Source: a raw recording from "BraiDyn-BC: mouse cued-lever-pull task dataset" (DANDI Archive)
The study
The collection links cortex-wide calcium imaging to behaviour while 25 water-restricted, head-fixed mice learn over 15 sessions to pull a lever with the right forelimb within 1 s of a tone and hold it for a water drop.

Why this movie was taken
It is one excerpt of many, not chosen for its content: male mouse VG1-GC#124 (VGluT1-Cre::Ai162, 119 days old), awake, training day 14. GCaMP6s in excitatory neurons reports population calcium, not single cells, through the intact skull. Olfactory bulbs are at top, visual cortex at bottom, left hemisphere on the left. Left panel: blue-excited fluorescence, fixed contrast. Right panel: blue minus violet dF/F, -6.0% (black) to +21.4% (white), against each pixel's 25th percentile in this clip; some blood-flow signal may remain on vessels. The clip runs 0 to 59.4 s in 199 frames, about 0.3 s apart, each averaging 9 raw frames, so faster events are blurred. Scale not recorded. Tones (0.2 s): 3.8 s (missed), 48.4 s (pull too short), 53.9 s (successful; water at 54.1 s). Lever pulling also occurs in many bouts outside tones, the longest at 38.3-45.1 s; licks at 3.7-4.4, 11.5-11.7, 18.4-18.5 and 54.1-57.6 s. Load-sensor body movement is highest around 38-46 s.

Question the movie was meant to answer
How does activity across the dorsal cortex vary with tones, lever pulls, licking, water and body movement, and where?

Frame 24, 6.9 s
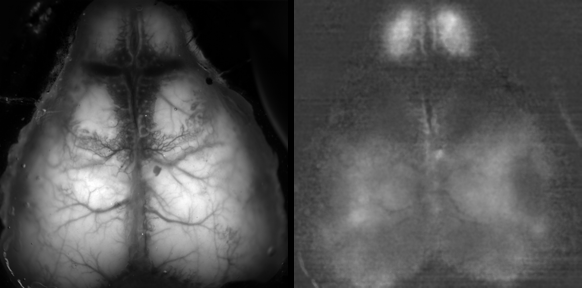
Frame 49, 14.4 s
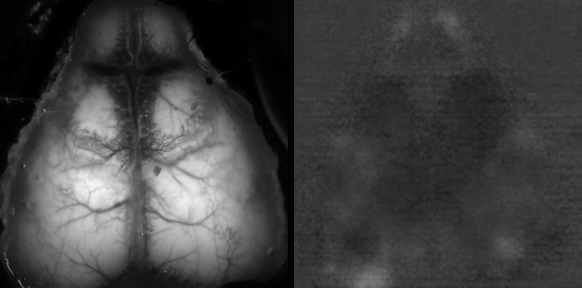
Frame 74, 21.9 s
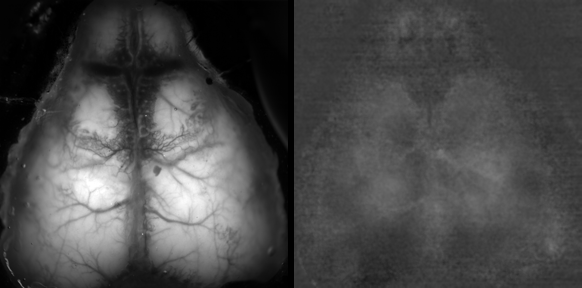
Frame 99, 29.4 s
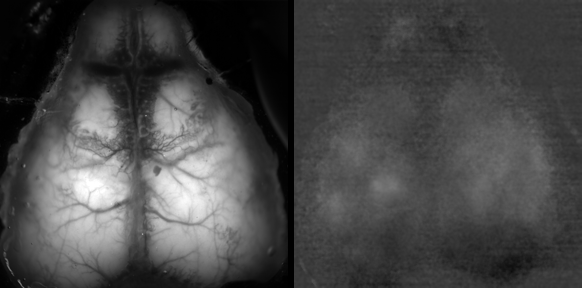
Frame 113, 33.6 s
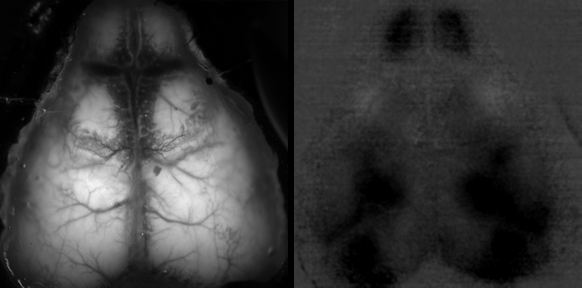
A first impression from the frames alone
Quiet-to-active cycling of cortex with nearly regular uncued pulling, about every 3 s for over half a minute. The bout onsets given in the notes (5.2, 8.2, 11.4, 15.4, 18.3, 21.6, 25.5, 28.5, 31.3, 34.4, 38.3 s) are 2.8-4.0 s apart, averaging about 3.3 s, with no tone in this stretch. The frames show cortex dropping to a quiet state and recovering around most of these pulls (15.0, 18.0, 25.2, 33.6-33.9 and 37.2 s are troughs). The rises differ in size, and those at 8.4 and 15.4 s are weak. The regularity stops after the long bout. Inference: a slow internal cycle of arousal or self-paced waiting may release both the pull and the cortical surge. Alternatively, the mouse pulls at a learned interval and cortex simply follows. The notes treat each bout separately and do not mention the spacing. One run in one clip cannot exclude chance.

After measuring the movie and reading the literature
Task rules can make early pulls look rhythmic
A mouse that kept pulling its lever too early, about every 3 seconds, showed a burst of cortical activity around 8 of 11 of those pulls, but the even spacing is no more regular than the task's restart-the-wait rule could produce, so this clip gives no evidence for a hidden brain clock.

What failed comes first. The claimed regular 3.3 s rhythm omitted a recorded bout at 20.3 s; restoring it doubles the interval CV, 0.14 to 0.27. The 5.2 s bout followed a tone and licks, leaving 11 uncued bouts. No test available here can establish that an internal clock, or anticipation, causes the pulls.

What is seen: cortex rose by more than 1 dF/F point around 8 of 11 uncued pulls (p=0.018; mean rise 3.1, p=0.0015). There was no appreciable rise at 8.2, 20.3 or 31.3 s. The bulbs are less clear (mean p=0.20). In two other movies the counts are 9 of 15 (another mouse) and 7 of 7 (same mouse, day 7), so 24 of 33 bouts in three clips from two mice. I claim nothing about the other 23 mice.

The task bounds the spacing. The paper says an early pull extends the wait by another 3-4 s. All 25 of 25 tones whose preceding event was a lever release came 3.0-4.1 s after it. A tone-free half minute can therefore contain only short gaps, and bout merging probably removes the shortest. Random pulling within these limits matches this clip (p=0.28-0.38 with a 1 s window), though a 0.5 s window makes it look more regular (p=0.018-0.065). The window is undocumented. Excerpting and merging could thus have produced the regularity; 0.3 s averaging could not, but it blurs which comes first.

Cortex goes with body movement: its link to the load sensor survives removal of the lever in 6 of 6 movies (partial r 0.35-0.73), whereas lever given movement is -0.08 here. The lever-locked part accounts, on held-out data, for 84% of cortical power near 3 s here, but 40% and 57% in the other two. Direction is open. Rises were at least 20% complete before onset in 2 of 11 pulls here and 2 of 7 in the same mouse's other movie, but in 12 of 15 in the other mouse. That speaks against cortex merely following the pull; posture before the lever threshold could explain it. In a mouse that rarely pulled, 20 of 22 cortical peaks were away from any bout.

The nearest paper opened, PMC9671502, already reports 3 s pull intervals under a 3 s lockout, pulls at preferred cortical phases, and oscillations likely enforced by repeated pulling. What is left is the cued-task version and its selection effect: a caution for users of this dataset. Confidence in the main explanation is about 65%; an internal or preparatory contribution, about 15%, is not excluded.

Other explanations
1. Learned interval timing (about 45%, compatible with the main explanation): pulls are timed just short of the cue. For: hazard climbs from 0.18/s (4 of 44 gaps at risk, 1-1.5 s) to 1.04/s (14 of 27, 2.5-3 s). Against: in this clip gaps are not separable from random; the excess depends on the merging window.

2. An internal slow cycle or preparatory process helps release the pull (about 15%, raised). For: pre-onset rises in 12 of 15 bouts of rec_16130712; surges without pulls in rec_16131038. Against: those surges are irregular (median 2.1 s, CV 0.6); only 2 of 11 pre-onset rises here; cortical state adds little to elapsed time (LR 4.8, 2 parameters, nominal p about 0.09; 34 pulls). Pre-onset rise may also be postural movement before the 1 mm lever threshold; 2 s load bins cannot tell.

3. Haemodynamic or motion artefact as the whole signal (about 3%): broad, region-structured, blood-flow corrected, but vessel residue is visible at 34.8 s (frame 117).

4. Chance run with no task rule (about 5%): it recurs in 2 other movies.

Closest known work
Nearest: PMC9671502 (opened in part): wide-field calcium in head-fixed mice making self-initiated lever pulls with a 3 s lockout. Four of six mice show inter-pull intervals peaking at 3 s; pulls fall at narrow phases of slow cortical oscillation; oscillations are 'likely enforced by repetitive and stereotyped recent lever pulls'. Same: about 3 s spacing linked to a task rule, cortex cycling with it. Left as new: the cued-task version, where early pulls only postpone the cue and tone-free stretches are thereby selected for short gaps, counted in 3 clips from 2 mice.

PMC12370711 (opened by keyword): related cued lever task with a 2.5-3.5 s added delay for early pulls; spacing of early pulls not found in passages seen.

PMC12005370 (opened by keyword): rats waiting to release a lever; premature responses called anticipatory; no wide-field imaging.

PMC13738511 and PMC13746218 (only abstracts available): resting rotational phase at a random cue predicts pulling; related to intrinsic phase, not to uncued spacing.

PMC12307678: source paper, opened in part.

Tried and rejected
Strict periodicity: CV doubles once the 20.3 s bout is restored. Internal clock as shown: the 3.3 s peak moves to 6.6 s after lever regression over 5-38 s (in-sample, 82% of band power removed; held-out 84% over 7-38 s). In-sample regression alone removes 23% for shifted levers, so the held-out figure is the one to use. 'Cortex simply follows the pull': not kept as a general claim after the onset test. Clear olfactory-bulb coupling in this clip: not kept once the tone-linked bout is excluded. Slow drift or shared rhythm as the source of the coupling: opposed by circular shifts and by swapping lever trains.

Averaging and excerpting: 9-frame averaging (0.3 s) blurs onset order and cannot make a 3 s cycle; whole-cortex averaging hides regional order; the 25th-percentile baseline sets only the zero level; bout merging and choosing a tone-free stretch can produce apparent regularity. The spectrum test found longer periods (about 6 s) in two frequently cued movies.

